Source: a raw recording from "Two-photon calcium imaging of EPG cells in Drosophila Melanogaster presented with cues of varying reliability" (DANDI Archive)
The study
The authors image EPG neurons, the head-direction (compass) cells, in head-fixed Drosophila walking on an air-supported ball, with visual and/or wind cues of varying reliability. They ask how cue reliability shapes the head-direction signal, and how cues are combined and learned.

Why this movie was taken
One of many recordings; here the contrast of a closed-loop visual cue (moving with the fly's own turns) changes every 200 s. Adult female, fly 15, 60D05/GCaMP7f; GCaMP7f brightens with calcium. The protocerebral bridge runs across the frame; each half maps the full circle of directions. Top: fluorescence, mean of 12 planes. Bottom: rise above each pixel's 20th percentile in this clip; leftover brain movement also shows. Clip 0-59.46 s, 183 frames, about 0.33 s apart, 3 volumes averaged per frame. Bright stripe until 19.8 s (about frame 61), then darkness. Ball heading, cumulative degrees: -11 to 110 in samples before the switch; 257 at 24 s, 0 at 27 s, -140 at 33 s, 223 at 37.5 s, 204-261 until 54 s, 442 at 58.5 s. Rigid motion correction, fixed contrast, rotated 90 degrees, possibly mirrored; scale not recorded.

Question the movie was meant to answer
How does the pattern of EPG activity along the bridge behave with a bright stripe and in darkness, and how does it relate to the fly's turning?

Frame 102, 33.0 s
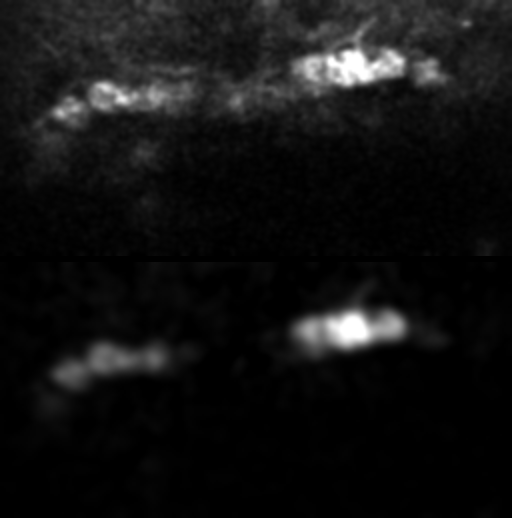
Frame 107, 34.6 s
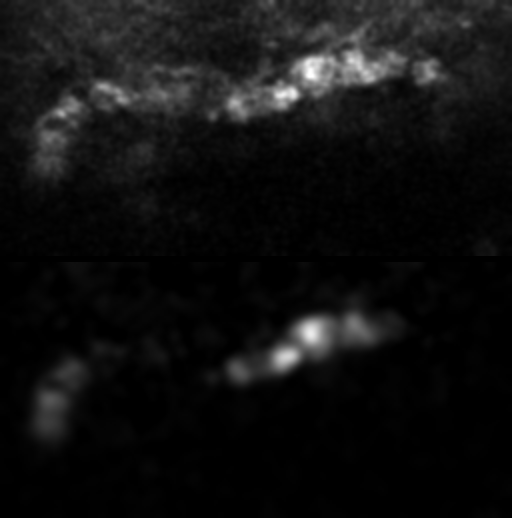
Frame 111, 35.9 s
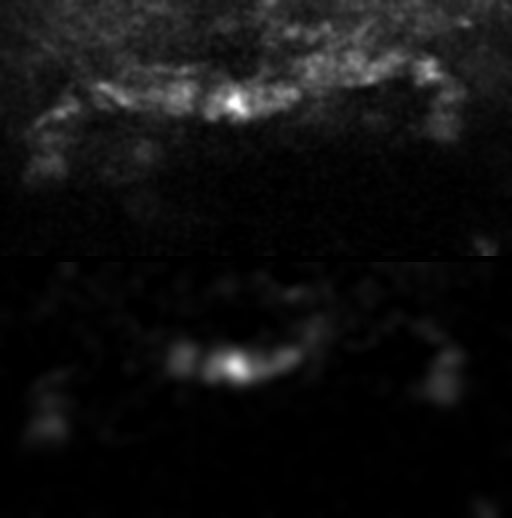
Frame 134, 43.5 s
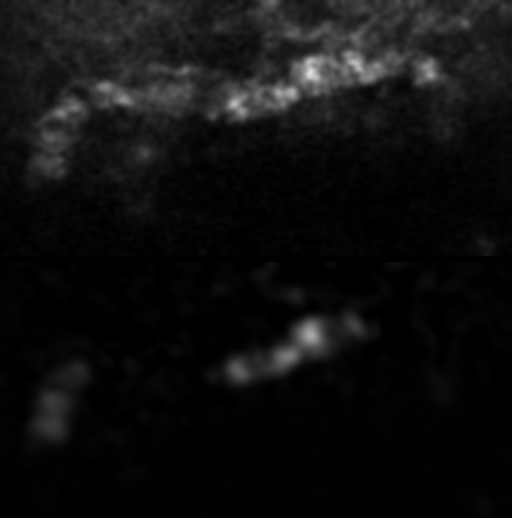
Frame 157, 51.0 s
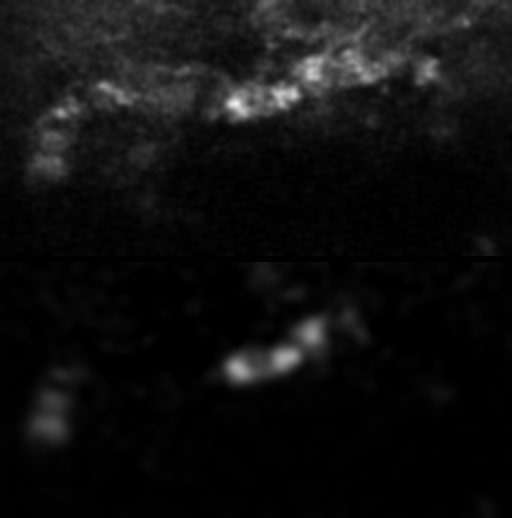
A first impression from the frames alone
In darkness the bump keeps relaxing to one favoured site, from both sides. Seen: three bump movements occurred while sampled heading changed little: the creep at 27-31 s, the slide back at 38-40 s and the handover at 57-58.5 s. The first came from the outer side, toward the midline. The other two came from across the seam. All three moved toward the same place, where the bump also sat from about 42 to 54 s and at 59.5 s. The pattern at 59.5 s closely resembles 23.8 s, although heading was then 257 and is now about 442 degrees (82 on the circle). The last move therefore appears to go away from the position the stripe-on mapping predicts, which argues against the summary's idea that a remaining cue restored the map. Inference: without a landmark the ring may not be a flat attractor. Unequal EPG excitation or Delta7 inhibition, or a learned ring-neuron bias left from the stripe, could create a preferred heading to which the bump relaxes when turning drive is weak.

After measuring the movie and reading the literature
In darkness, one fly's compass favoured one direction
In a single fly, during 38 seconds after its landmark vanished, the compass activity followed turns at about half strength and tended to move toward one place in the brain map (20 of 25 short intervals), but a rebound after turns, an unnoticed fixed cue or chance has not been excluded and no second dark recording was available.

The fly's compass is a bump of EPG activity, seen twice along the bridge. It should move opposite to ball heading and hold still when the fly does. The first reader saw it move to one place in the dark without turning, from both sides.

The decisive tests cannot be run here: no second dark block, no full-rate ball trace, no other fly in darkness. What follows is one fly and 38 s.

Traced glomerulus by glomerulus, the reader's three movements are real, 3 of 3 toward right glomeruli 1-3 and the outer left tip. Two are slides; the third is a fade and regrowth, and the second accompanies a 19 degree turn. With the stripe on, the bump tracks heading with slope near 1.17; in darkness slope is about half.

Chosen events prove little, so I scored all 25 dark intervals with the site estimated without each one. Twenty of 25 move toward it after allowing for turning, and 16 of 20 when the reader's events are left out; the strictest tracker gives 14 of 20, p=0.058. A half-gain integrator with a site pull beats integration alone by 15 AICc units, by 12 without the events, and with each bump copy separately. Passing simulated integrators through an idealised bump with the measured baseline never produced as large a pull, 0 of 500.

Other measurements go against a firm claim. A single fitted trajectory explains 90% of the bump's variance, but 113 of 429 simulated integrators do so too, and its advantage over integration has p=0.06. A rebound after turns is rejected over the whole stretch but not within either half. The fitted site shifts by about 30 degrees between the first and last 20 s. In the stripe block the bump never came within 98 degrees of the site, so the missing pull there says little. Three stripe-on movies of other flies show no significant pull, though a stripe would mask it.

The cause is untested. Unequal circuit weights, as the reader proposed, would do this; so would stray light or ball air fixed relative to the fly, which would also lower gain and yield to a bright stripe. A retained stripe map adds nothing, and the last move does go away from it.

The source paper reports low encoding accuracy in darkness; I found no favoured site in the passages read. Noorman et al. (PMC11537979) looked for stereotyped drift in darkness and saw none, fitting 8 or 16 sites per turn. What is left as new is a lead: one fly whose dark compass seems to favour one direction.

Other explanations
1. Fly-fixed cue (stray light, glow, ball air): predicts a single stable point, low gain, override by a bright stripe. Untested. The source control excludes the moving nozzle's image, not fixed cues. About 35%.
2. Rebound after turns: all 3 events follow a large opposite turn. Whole stretch: AICc 166.1 against 156.2, p about 0.01. Within halves not rejected, p=0.40 and 0.06. About 20%.
3. Low-gain integration plus noise: p=0.0003 by intervals, but 25 of 429 by trajectory. About 15%.
4. Circuit asymmetry or learned weights (the reader's mechanism): untested. About 25%.
5. Retained stripe map rotating with the fly: no gain (AICc 174.3). Under 5%.
6. Ball slip or FicTrac error, hidden turns: a there-and-back turn leaves no net shift; otherwise not testable from 1.5 s samples.
7. Eight or 16 discrete sites: not tested separately; a single broad basin suggests otherwise.

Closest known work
PMC11537979 (Noorman et al. 2024, opened): nearest. EPG bump in flies walking in darkness; drift while stopped and residual velocity by bump position. Same question, opposite outcome: no apparent drift to stereotyped orientations. Differs: ellipsoid body, sinusoid fits only at 8 and 16 cycles per turn, so a once-per-turn pull was not what was fitted, although its initial/final distributions and binned curves might show one. Left as new: one fly with movement consistent with one broad site.
PMC9286743 (Vafidis et al. 2022, opened): model; says asymmetric connectivity and noise may make the bump drift.
PMC5440168 (Turner-Evans et al. 2017, opened): tracking in darkness with slow drift; no site in passages read.
PMC10060160 (Ajabi et al. 2023, opened): mouse drift in darkness and landmark memory trace.
Seelig and Jayaraman 2015, cited in these, was not found or opened.

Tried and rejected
Opposite turning sign (stripe R 0.47 vs 0.97); separate gains for left and right turns, stripe-map pull, constant drift. dF/F weighting gives the same result (AICc 179.5 to 168.5).
Could processing produce it? Projection and baseline: 0 of 500 simulated integrators passed through an idealised bump profile with the measured baseline and noise reached the observed pull. Averaging 3 volumes (0.33 s) and slow GCaMP could make a fast move look like a fade and regrowth, so the last event's form is uncertain; the net shift stays. The 12-plane mean cannot show depth motion; in-plane shift <= 0.8 px, brightness down 4%. Excerpting: the clip starts 19.8 s before the switch and holds about 40 of 200 s of darkness, so the pull could be a chance stretch; this is not excluded. Saturation at most 0.5% of the fluorescence panel in any frame, no duplicated frames.
Withdrawn from my first draft: R2 0.90 as evidence, and the missing pull in the stripe block as a contrast. The g=1.1 trajectory run was poorly converged and is not used.

